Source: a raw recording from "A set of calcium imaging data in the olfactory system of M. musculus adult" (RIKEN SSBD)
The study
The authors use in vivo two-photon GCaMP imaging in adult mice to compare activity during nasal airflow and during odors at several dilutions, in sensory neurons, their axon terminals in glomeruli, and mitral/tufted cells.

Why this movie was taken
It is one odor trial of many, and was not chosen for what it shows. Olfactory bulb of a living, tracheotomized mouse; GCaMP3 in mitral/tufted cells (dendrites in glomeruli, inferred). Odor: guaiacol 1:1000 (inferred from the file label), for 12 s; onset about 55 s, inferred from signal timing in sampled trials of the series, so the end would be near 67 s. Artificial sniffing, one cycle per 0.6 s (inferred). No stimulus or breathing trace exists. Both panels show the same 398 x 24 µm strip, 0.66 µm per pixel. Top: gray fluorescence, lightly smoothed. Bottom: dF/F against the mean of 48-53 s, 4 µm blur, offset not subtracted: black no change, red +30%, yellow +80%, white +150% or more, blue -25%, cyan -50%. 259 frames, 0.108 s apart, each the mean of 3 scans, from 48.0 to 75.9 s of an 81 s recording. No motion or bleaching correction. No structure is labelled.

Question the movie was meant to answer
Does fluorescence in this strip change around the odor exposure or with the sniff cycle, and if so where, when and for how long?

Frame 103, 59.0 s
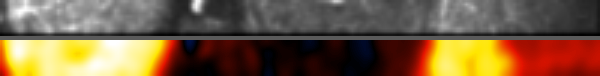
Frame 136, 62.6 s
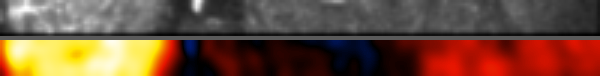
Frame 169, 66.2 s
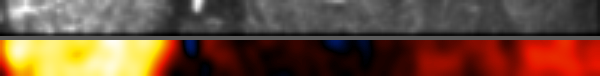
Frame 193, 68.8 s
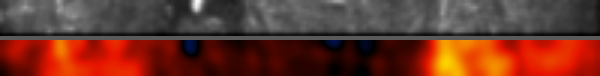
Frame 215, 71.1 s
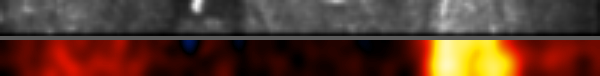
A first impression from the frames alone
At a similar fluorescence level, the same dendrites are modulated more deeply by each sniff in the rebound than during the odor. Seen, from the note measurements: near a 100% peak at 59.1 s the swing per sniff is roughly 25%, while at 100% peaks around 70 s the troughs are about 55-63%, a swing near 40%, later about 45%. Comparing the same tissue at similar brightness reduces the chance that indicator saturation or nonlinearity explains it. Inference: excitation during the odor has a larger tonic part carried across sniffs, while the rebound is mostly renewed by each inhalation. That would fit sensory neurons held depolarized in odor and allowed to repolarize between sniffs afterwards. A change in inhibition that truncates each volley could do the same.

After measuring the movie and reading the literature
Deeper sniff swings after odor, mostly signal lag
In one smell-processing unit of a mouse's olfactory bulb, the calcium signal swings more with each sniff in a rebound after the odor than at the same brightness while the odor response fades, but the slow decay of the calcium signal accounts for nearly all of that in three of four trials.

Tests that could not be run come first: no sensory-terminal, other-dilution or blank movie and no stimulus trace were offered, so nothing here bears on why receptor input would change. The test of a tonic component that could be run came out mostly against it.

The structure is one glomerulus-like patch of neuropil. Its signal jumps at odor onset, collapses within about five seconds while odor is presumed present, and rebounds from about 68.5 s with every sniff. At equal brightness the sniff swing is larger in the rebound in 4 of 4 trials of one field: x1.57, x1.64, x2.32 and x1.73, and in every non-overlapping window (18 of 18). Gamma, clipping, motion, peak sampling and phase do not account for it; averaging and blur act alike on both epochs. The pixel maps match (0.96-0.98), but many dendrites are pooled, so 'the same dendrites' is inference.

Matching brightness controls for static saturation, not for history. A drive with the same modulation depth in both epochs, passed through each movie's own decay as measured in the neighbouring glomerulus, predicts x1.35-1.44, x1.44-1.55, x1.78-1.91 and x1.71-1.89 in the same order. Three of four trials are within 16% of that null; FOV1_16 exceeds it by 22-31%. After deconvolution, swing relative to mean is lower in the odor only for the first one or two sniffs and then equals or exceeds the rebound in 4 of 4.

Some measurements favour a real change: short decays of 0.2-0.4 s are insufficient, deconvolved swings at matched mean remain x1.28-1.82 larger, and the kernel is borrowed from a glomerulus in which odor may linger. A pedestal of about 0.2 dF/F narrows the gap without closing it. The right-hand region shows the reverse, with smaller swings after the odor in 4 of 4, which argues against a change in nasal airflow and fits lag on a falling signal.

The nearest paper opened, PMC8059884, already shows that tonic and inhalation-locked input to mitral/tufted dendrites shift with concentration; PMC13066794 reports glomerular responses after odor. The probable source paper could not be opened.

Verdict: a repeatable hysteresis in one glomerulus, chiefly signal lag, with a small and unproven remainder that is clear in one trial of four.

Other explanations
(a) Real loss of per-sniff drive during the odor, on top of lag: about 20%. For: FOV1_16, and matched deconvolved swings. Against: 3 of 4 trials lie within 16% of the null and deconvolved depth equalises by about 60 s.
(b) Sensory neurons held depolarized: one possible cause of (a), not testable in mitral/tufted signal. (c) Presynaptic or glomerular inhibition, or lingering odorant: likewise not separated.
(d) Separate tonic pedestal of about 0.2 dF/F (late-odor level; other dendrites or haze): subtracting it raises odor depth to 0.57/0.58/0.44/0.52 against raw rebound 0.54-0.55; with the pre-rebound level also removed from the rebound, 0.63-0.66, so a gap remains. Haze beside the ROI is small (0.02-0.06 v 0.20 gray units).
(e) A change in nasal airflow after the odor: unlikely. The right-hand region goes the other way in 4 of 4, swing 0.29-0.36 in odor at 59.2 s against 0.10-0.13 at 69.4 s at about the same or slightly lower mean. That reversal is itself on a falling signal, as lag predicts.
(f) Static saturation: unlikely at matched brightness; it may shape the small swings near the 56-58 s peak. (g) Peak sampling, baseline slope, motion, phase change, different tissue: rejected. Dendrite subsets within the neuropil are not resolved.

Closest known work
Nearest, PMC8059884 (opened): glutamate on mitral/tufted dendrites; higher concentration gives more adaptation, sometimes a larger tonic part, and lower inhalation coherence (0.86 -> 0.56). Same: tonic and phasic parts vary within a glomerulus. Differs: across concentrations during odor. Left as new here: only the odor-versus-rebound hysteresis at matched brightness, in one glomerulus, mostly explained by lag.
PMC13066794 (opened): mouse mitral/tufted glomeruli show OFF responses and rebound after suppression; no sniff-by-sniff depth in the passages returned; here the glomerulus was first excited.
PMC7198493 (opened): receptor neurons silenced by sustained depolarization, mainly without OMP; a candidate mechanism, not glomeruli.
PMC6397952 (opened): mitral/tufted spikes signal concentration decrements; no depth comparison.
PMC7378796 (opened): sniff-locking of receptor and projection neurons; no rebound comparison in passages read.
PMC6597857, PMC11908152: abstracts only. Lecoq et al. 2009: a lead from citations.

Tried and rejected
Could projection or averaging make it? Three-scan averaging and smoothing are the same in both epochs at the same sniff period, so they lower both swings alike; both panels give the result. Pooling many dendrites in the ROI cannot be excluded. The excerpt starts at 48 s but includes both epochs. Gamma or clipping, motion and location, phase, falling baseline and peak sampling rejected. Not rejected: slow calcium decay; kernels with 25-40% of a 2-3 s part give a null of x1.5-2.4. Not run because no movie was offered: sensory terminals, other dilutions, blanks, stimulus trace.

